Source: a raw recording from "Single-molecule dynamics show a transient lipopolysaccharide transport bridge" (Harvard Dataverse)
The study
The authors film single dye-labelled subunits of the machine (LptA, B, C, D or E), which carries LPS from the inner to the outer membrane, in bacteria (inferred to be live Escherichia coli), to follow their movement and how long spots last.

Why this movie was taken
It is one of several recordings of labelled LptB in cells carrying an arabinose-inducible LptC-LptA fusion protein, collected with and without arabinose for comparison. This one is induced, according to the file name; the concentration is unknown. Grey: LptB, the cytoplasmic ATPase of the inner-membrane complex (inferred from strain numbers; tag and dye unknown). Cell outlines are not shown. TIRF lights only the side of each cell next to the coverslip. 150 frames, 0.50 s apart, 0 to 74.8 s: the start of a 200 s recording. Spot-rich 30.7 µm square crop, 0.080 µm per pixel, no scale bar. Lightly smoothed, static background subtracted, fixed contrast; the brightest objects saturate. No drift or bleach correction; no stimulus during the movie. Spots can vanish by bleaching, blinking or leaving the lit zone; some may be dye stuck to the glass. Brightness and spot counts are not comparable between movies.

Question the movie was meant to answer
When the LptC-LptA fusion is induced, how do LptB spots behave over time, and how long does each remain visible in one place?

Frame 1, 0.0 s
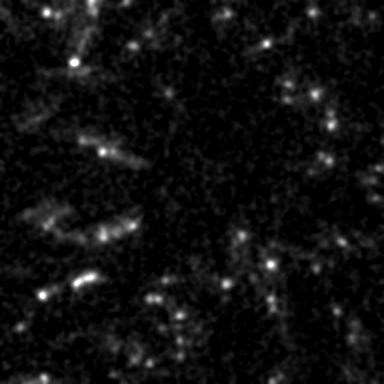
LptB is the cytoplasmic ATPase of the LPS exporter. From other work, a pair of LptB subunits drives the inner-membrane partners LptF and LptG, which pull LPS out of the membrane and pass it to LptC. LptA then forms a periplasmic bridge to LptD and LptE in the outer membrane, so each ATP cycle pushes LPS along a protein track. A complex joined to that bridge should be held nearly still, because outer-membrane proteins barely diffuse, whereas an unbridged complex should drift in the inner membrane. Inducing the LptC-LptA fusion ties two links of the chain together; the test is whether LptB then stays put, and for how long.

At the start, labelled LptB is found both as compact, diffraction-limited spots, probably one or a few molecules each, and as fainter elongated haze a few micrometres long that probably follows the lit face of rod-shaped cells. Several spots sit on such haze, as expected for slow LptB among faster or unresolved molecules. The short, saturated curved band in the lower left must hold several labelled LptB molecules too close to separate. One frame cannot show which spots are bridged, drifting or dye stuck to the glass; persistence and movement must decide.

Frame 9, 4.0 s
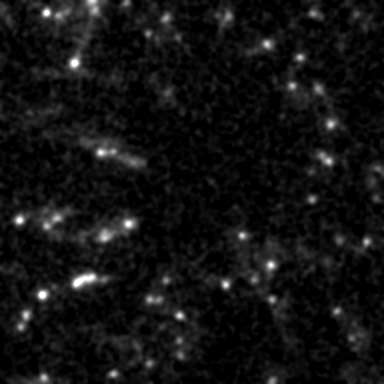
LptB is showing three behaviours side by side: some molecules are held still, some creep, and others move too fast to resolve. Many compact spots, including the lone one beside the curved band and several in the right half, stay well within a spot's width for 4 s. A freely drifting inner-membrane complex would probably have wandered several tenths of a micrometre or more by then, so these molecules are likely anchored. A bridge to the outer membrane fits, but dye on the glass would look the same, and other inner-membrane proteins can be confined without one: TonB stays within about 0.3 µm (PMC5147803). The curved band keeps its shape, so its LptB is not spreading along the cell.

In the elongated haze above that band, the signal reshuffles from frame to frame, as expected for fast LptB. At its far left end, a spot appears by 1.5 s and creeps about 0.4 µm by 4.0 s; another, at the edge of the upper-right haze, creeps about 0.3 µm. Such LptB may be loosely tethered. Another spot joins a neighbour below the band, by capture or dye recovery. One spot near the top disappears between 0.5 and 1.5 s, by bleaching, blinking or release.

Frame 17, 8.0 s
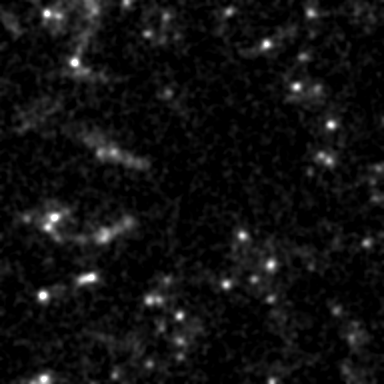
Some compact LptB is moving slowly while much of the rest stays put. At the far left end of the arc above the curved band, the spot that appeared by 1.5 s stays bright until 6.5 s, dims at 7.0 s and is gone by 7.5 s. It travels about 0.7 µm along the cell in those 5 s. The spot at the edge of the upper-right haze likewise covers about 0.7 µm between 2 and 7.5 s. Both are far slower than the haze yet too mobile for a rigid bridge, so these LptB may be loosely tethered or slowed in the inner membrane. Only a weak signal remains near the far-left spot's last position at 8.0 s. The right end of the arc dims over the same second, and the pair below the band fades out between 4.0 and 6.5 s; bleaching, blinking or release would fit each loss.

The curved band abruptly shortens from its lower-left end after 6.5 s, so its LptB is being lost locally rather than spreading. The steady lone spot beside it argues against defocus. That spot and several in the right half have now held position for 8 s, consistent with long-lived anchoring or dye on glass.

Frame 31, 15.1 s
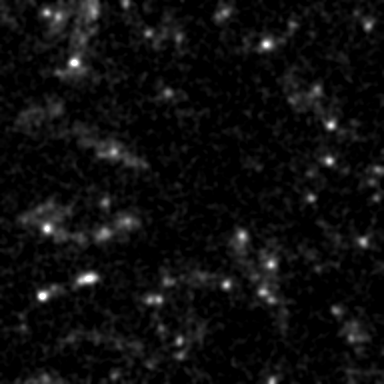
LptB sites are partly intermittent, so a vanished spot need not mean a broken bridge. At the left end of the arc above the curved band, one spot fades by 9.0 s. Its neighbour nearly disappears at 10.5 s, then returns within about 0.2 µm of its old place and is bright again by 12.0 s. Dye blinking on a single tethered LptB explains this most simply; a new LptB captured there is possible. Farther out at the left end, a spot lights again from 11.0 s to about 12.6 s, close to where the earlier creeping one ended.

Elsewhere, a bright spot below the close pair right of the curved band drops out after 12.0 s with no visible drift, fitting bleaching or sudden release. Other spots appear, including one above the arc from 14.1 s. The slow spot at the edge of the upper-right haze moves back and forth by a few tenths of a micrometre, so its motion looks diffusive rather than directed.

The curved band has not kept shortening. The lone spot beside it and several in the right half have now stayed put for 15 s, far longer than free membrane diffusion should allow, though stuck dye remains possible.

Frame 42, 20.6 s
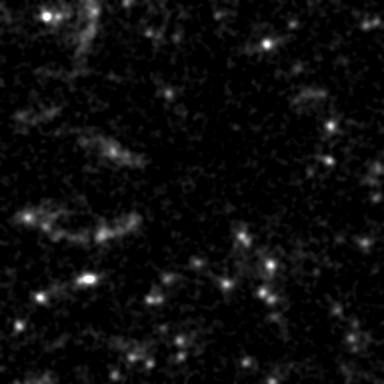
LptB keeps fast and held populations, and single cells now show them together. The oblique haze above the arc is two overlapping rod-shaped cells. Where they meet, one LptB spot stays at the same point for the whole interval while the surrounding haze reshuffles, breaking into beads at 18.6 s and smoothing again a second later. One bead, about 1 µm from the held spot, lies where a bright spot stood in the first 8 s, so that site may be lit repeatedly. This fits an anchored, probably bridged complex among mobile LptB. Its place within a cell's signal makes stuck dye less likely, though not excluded.

Other stays end abruptly. A bright spot near the top left disappears between 16.1 and 16.6 s, leaving the nearby haze; bleaching or release would explain this. The spot above the arc is last seen at 16.1 s, about 2 s after appearing. At the arc's left end, the two sites brighten and dim at different times, supporting blinking or repeated capture.

Beyond the lone spot beside the curved band, a new bright LptB spot appears at 20.1 s. The lone spot itself shifts about 0.2 µm after 19.6 s while its neighbours stay fixed, perhaps slight movement or switching between unresolved dyes. Several right-half spots have now held for 20 s.

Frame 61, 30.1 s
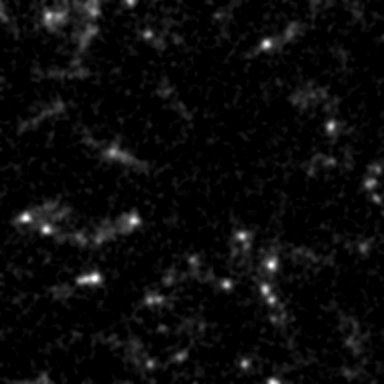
Several compact LptB spots are now lost abruptly, while others stay at the same sites past 30 s. Of the two bright spots to the lower left of the curved band, the farther, which lit at about 20 s, disappears between 23.6 and 25.1 s after a stay of only 4 to 5 s. The nearer, lit since the start, goes between 28.6 and 30.1 s. Neither visibly drifts first, and faint haze remains beside the nearer site. Bleaching would explain this simply; after release, LptB could blur into the haze within a frame or two. A right-half spot also fades between 25.1 and 27.1 s, but the one just above it holds.

The curved band resolves into at least two fixed sites less than 1 µm apart, so it is probably a cluster of anchored LptB or stuck dye. At the arc's left end, the inner site is bright from 23.6 s and the outer one dims, then recovers; both are bright by 30.1 s. The two lie in different cells, as the arc is several adjoining rods, so their independent flicker is expected. The inner site also wanders by about 0.3 µm, unlike the right-half sites, so its LptB is probably tethered more loosely.

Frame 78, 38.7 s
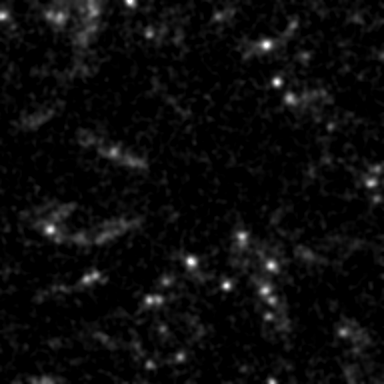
Single LptB sites are switching on and off independently, while the mobile pool in the same cells persists. In the arc, the right-end spot is lost between 31.6 and 33.1 s and the outer left one between 34.1 and 35.6 s, yet haze still runs through both their cells and the inner site stays lit. Loss of a whole cell from the lit zone is therefore unlikely; bleaching, blinking or bridge release remain possible. In the right half, a spot steady since the start drops at 30.6 s without moving and only weakly recovers near 36 s.

New stays also begin. Near the upper-right haze, a spot flickers at one place from 31.6 s, then is bright from 34.1 s and holds position through 38.7 s, suggesting capture of a drifting LptB or dye recovery. The lone spot beside the band relights from about 31.1 to 33.1 s at the place where it went dark, so its loss was partly reversible, most simply by blinking. The band briefly brightens at 31.6 s, then dims with its two sites still resolved, arguing against spreading.

Several other right-half spots have now held for nearly 39 s, fitting stable bridges or stuck dye.

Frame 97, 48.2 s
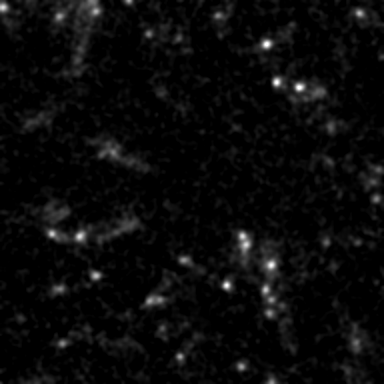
LptB probably keeps entering and leaving the held state within cells that retain a mobile pool. In the arc, a weak signal about halfway along becomes a bright spot by 43.2 s, peaks near 45.2 s and remains at 48.2 s, suggesting capture of a drifting LptB or recovery of an anchored dye. In the oblique pair of cells, another spot is lit from 39.2 s to about 45 s, 0.9 µm from the long-held one. It lies within about 0.1 µm of a spot seen in the first 8 s, so one anchored dye has blinked or one fixed partner has captured LptB again. The long-held spot beside it keeps its place and much the same brightness through the interval.

Not every compact spot is strictly fixed. The arc's inner site creeps about 0.3 µm along the cell while dimming, and the spot beside the upper-right haze vanishes by 40.2 s, replaced by 41.7 s about 1.2 µm away. That could be release and recapture of one LptB or two different molecules.

The band loses one of its two sites by 41.7 s while the other stays put. Several right-half spots hold for 48 s, still fitting stable bridges or stuck dye.

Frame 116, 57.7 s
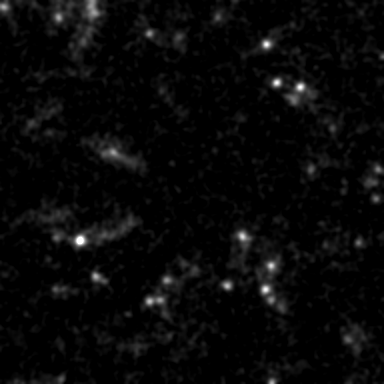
LptB at the site partway along the arc now probably includes more than one molecule. Its spot brightens to saturation by 49.7 s, dims at 54.7 s, then recovers by 56.2 s. When dim, it sits about 0.2 µm from its bright position, as expected if one of two unresolved, neighbouring LptB blinks. Small local motion of a single complex is possible, so a lasting spot need not be one uninterrupted stay. The arc's inner left site flickers and creeps a few tenths of a micrometre farther along the cell, while haze persists.

Beside the topmost held spot of the lower right-hand group, a second LptB lights about 0.7 µm away, sits about 0.45 µm away by 49.2 s and is lost between 52.2 and 52.7 s. Beside the right-hand spot of the upper-right pair, another is bright from 48.7 s and gone by 53.2 s. Both long-held neighbours stay put. These fit brief capture within a local mobile pool, or blinking. A spot at lower left also lights for about 3 s from 48.7 s, where LptB was seen in the first 6 s. Two isolated spots near the bottom are lost between 54.7 and 57.7 s without visible drift, by bleaching or release.

The long-held spot in the oblique pair of cells keeps its place and brightness. Several right-half spots have held for nearly 58 s, still fitting stable bridges or stuck dye.

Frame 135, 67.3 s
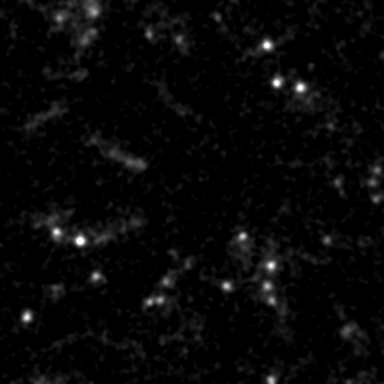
LptB appears to make several short stays, each a few seconds long, close to sites that hold much longer. Beside the topmost held spot of the right-hand group, a second LptB about 0.45 µm away is bright near 62.2 s, dims, brightens again from 63.8 s and is gone by 65.8 s, while the original stays put. A second LptB sat about as far away some ten seconds earlier, so one place may be refilled or one dye may blink. Farther right, a spot holds from about 60.7 s and is weak by 67.3 s; a neighbour about 1 µm away lasts only from about 62.8 to 65.3 s. Brief capture in a partial or short-lived bridge would fit, but so would blinking.

In the oblique pair of cells, the long-held spot drops to the level of the haze between 61.2 and 62.2 s, after about 61 s at one place and nearly steady brightness. A single abrupt step fits one dye bleaching or one LptB being released. Haze persists there, so mobile LptB remains. The arc's inner left site dips near 58 s, recovers by 59.7 s and keeps shifting slightly, so it is not strictly fixed.

A bright spot at lower left from 65.8 s lies within about 0.3 µm of where spots lit near 4 s and 49 s, so repeated lighting of one site is likelier than fresh dye landing on glass. Several right-half sites now reach 67 s.

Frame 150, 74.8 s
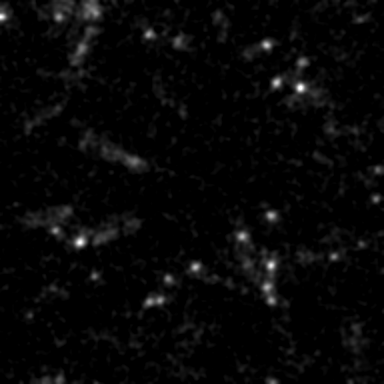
LptB continues to show short stays of a few seconds beside sites that hold far longer. Above the vertical row in the right half, a spot appears by 69.3 s and stays fixed through 74.8 s. Another, below the close pair, lasts from about 69 to 73.3 s. Brief capture into a bridge would fit both, as would dye blinking. The isolated spot left of the row, lit at the same point since the start, is lost within half a second after 73.3 s. It did not drift first, so this long stay ends as abruptly as the short ones, by bleaching or sudden release. The row itself persists.

Near the close pair, a spot clear by 71.3 s sits about 0.5 µm farther along its cell by 73.3 s, suggesting slow movement or replacement by a second LptB. The lower-left spot fades by 72.3 s, after roughly 6 s.

The oblique pair of cells and the arc keep their mobile haze. Several right-half sites reach about 75 s, where this excerpt ends, so their full stays are unmeasured. They sit within or at the ends of hazy, rod-shaped cells, which favours anchoring over stuck dye without excluding it. The movie alone cannot assign any of this to the fusion.

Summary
LptB powers LPS export from the cytoplasmic side of the inner membrane. From other work, complexes bridged through LptC and LptA to the outer membrane should be nearly immobile, while unbridged ones drift. With the fusion induced, the movie shows three behaviours. Mobile LptB forms reshuffling haze that outlines rod-shaped cells, including the several adjoining cells of the arc and the oblique pair. Compact spots hold position within it, the steadiest to about 0.03 µm. A few spots creep: two early ones cover about 0.7 µm in 5 to 6 s.

Some stays last seconds, such as the spot beyond the lone one, lit from about 20 to 24 s. Others are long but end in a single step: the oblique pair's held spot after about 61 s, and an isolated right-half spot after 73 s. New stays begin too: the arc's midway site, bright from 43.2 s, still holds at 74.8 s, although it flickers. The curved band dwindles stepwise to one weak spot. Total signal falls by more than half, as expected if dyes bleach throughout. Capture and release are plausible, but bleaching and blinking could mimic them.

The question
Partly answered. About two thirds of spots tracked for at least 5 s stay within roughly 0.1 µm, and visible stays range from about 2 s to at least 75 s. The 0.0, 15.1, 30.1, 57.7 and 74.8 s frames show several right-half sites persisting; 52.2 to 52.7 s and 73.3 to 73.8 s bracket the ends of a short and a long stay. Most of the longest stays are cut off by the excerpt, so no typical lifetime can be given. Blinking may split one stay, and successive molecules may merge into one. Most long-held sites lie on cell-shaped haze, so stuck dye is unlikely to explain them all. Two uninduced recordings, tracked the same way, also hold mostly fixed spots, some lasting over 30 s, with a similar typical visible time of about 5 s. No effect of the fusion is evident from this small comparison, and without bleaching controls visible time cannot be equated with bridge lifetime.

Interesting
1. The oblique pair's mobile haze outlasts its long-held spot, which is lost between 61.2 and 62.2 s. Mobile LptB may be replenished from the cells' unlit side, while held LptB bleaches in place. High confidence in the observation, low in the cause. Test: vary laser power and frame interval, and photobleach the lit face to watch recovery.

2. Sites relight where they went dark. In the oblique pair, a spot 0.9 µm from the long-held one is lit for the first 8 s and again from 39 to 45 s, within about 0.1 µm; the lone spot beside the band also relights after 30 s. One anchored LptB may blink, or a fixed outer-membrane partner may capture LptB repeatedly. Good confidence that the sites recur, low in recapture. Test: two-colour imaging of LptB with LptD, plus fixed-cell blinking controls.

3. The arc's inner site creeps about 0.8 µm along its cell by 56 s, flickering on the way, while right-half sites do not move. This could be a loosely tethered complex between bridged and free states, or a succession of unresolved neighbours. Moderate confidence in the shift, low in the cause. Test: faster tracking with sparser labelling, comparing cells with and without arabinose.

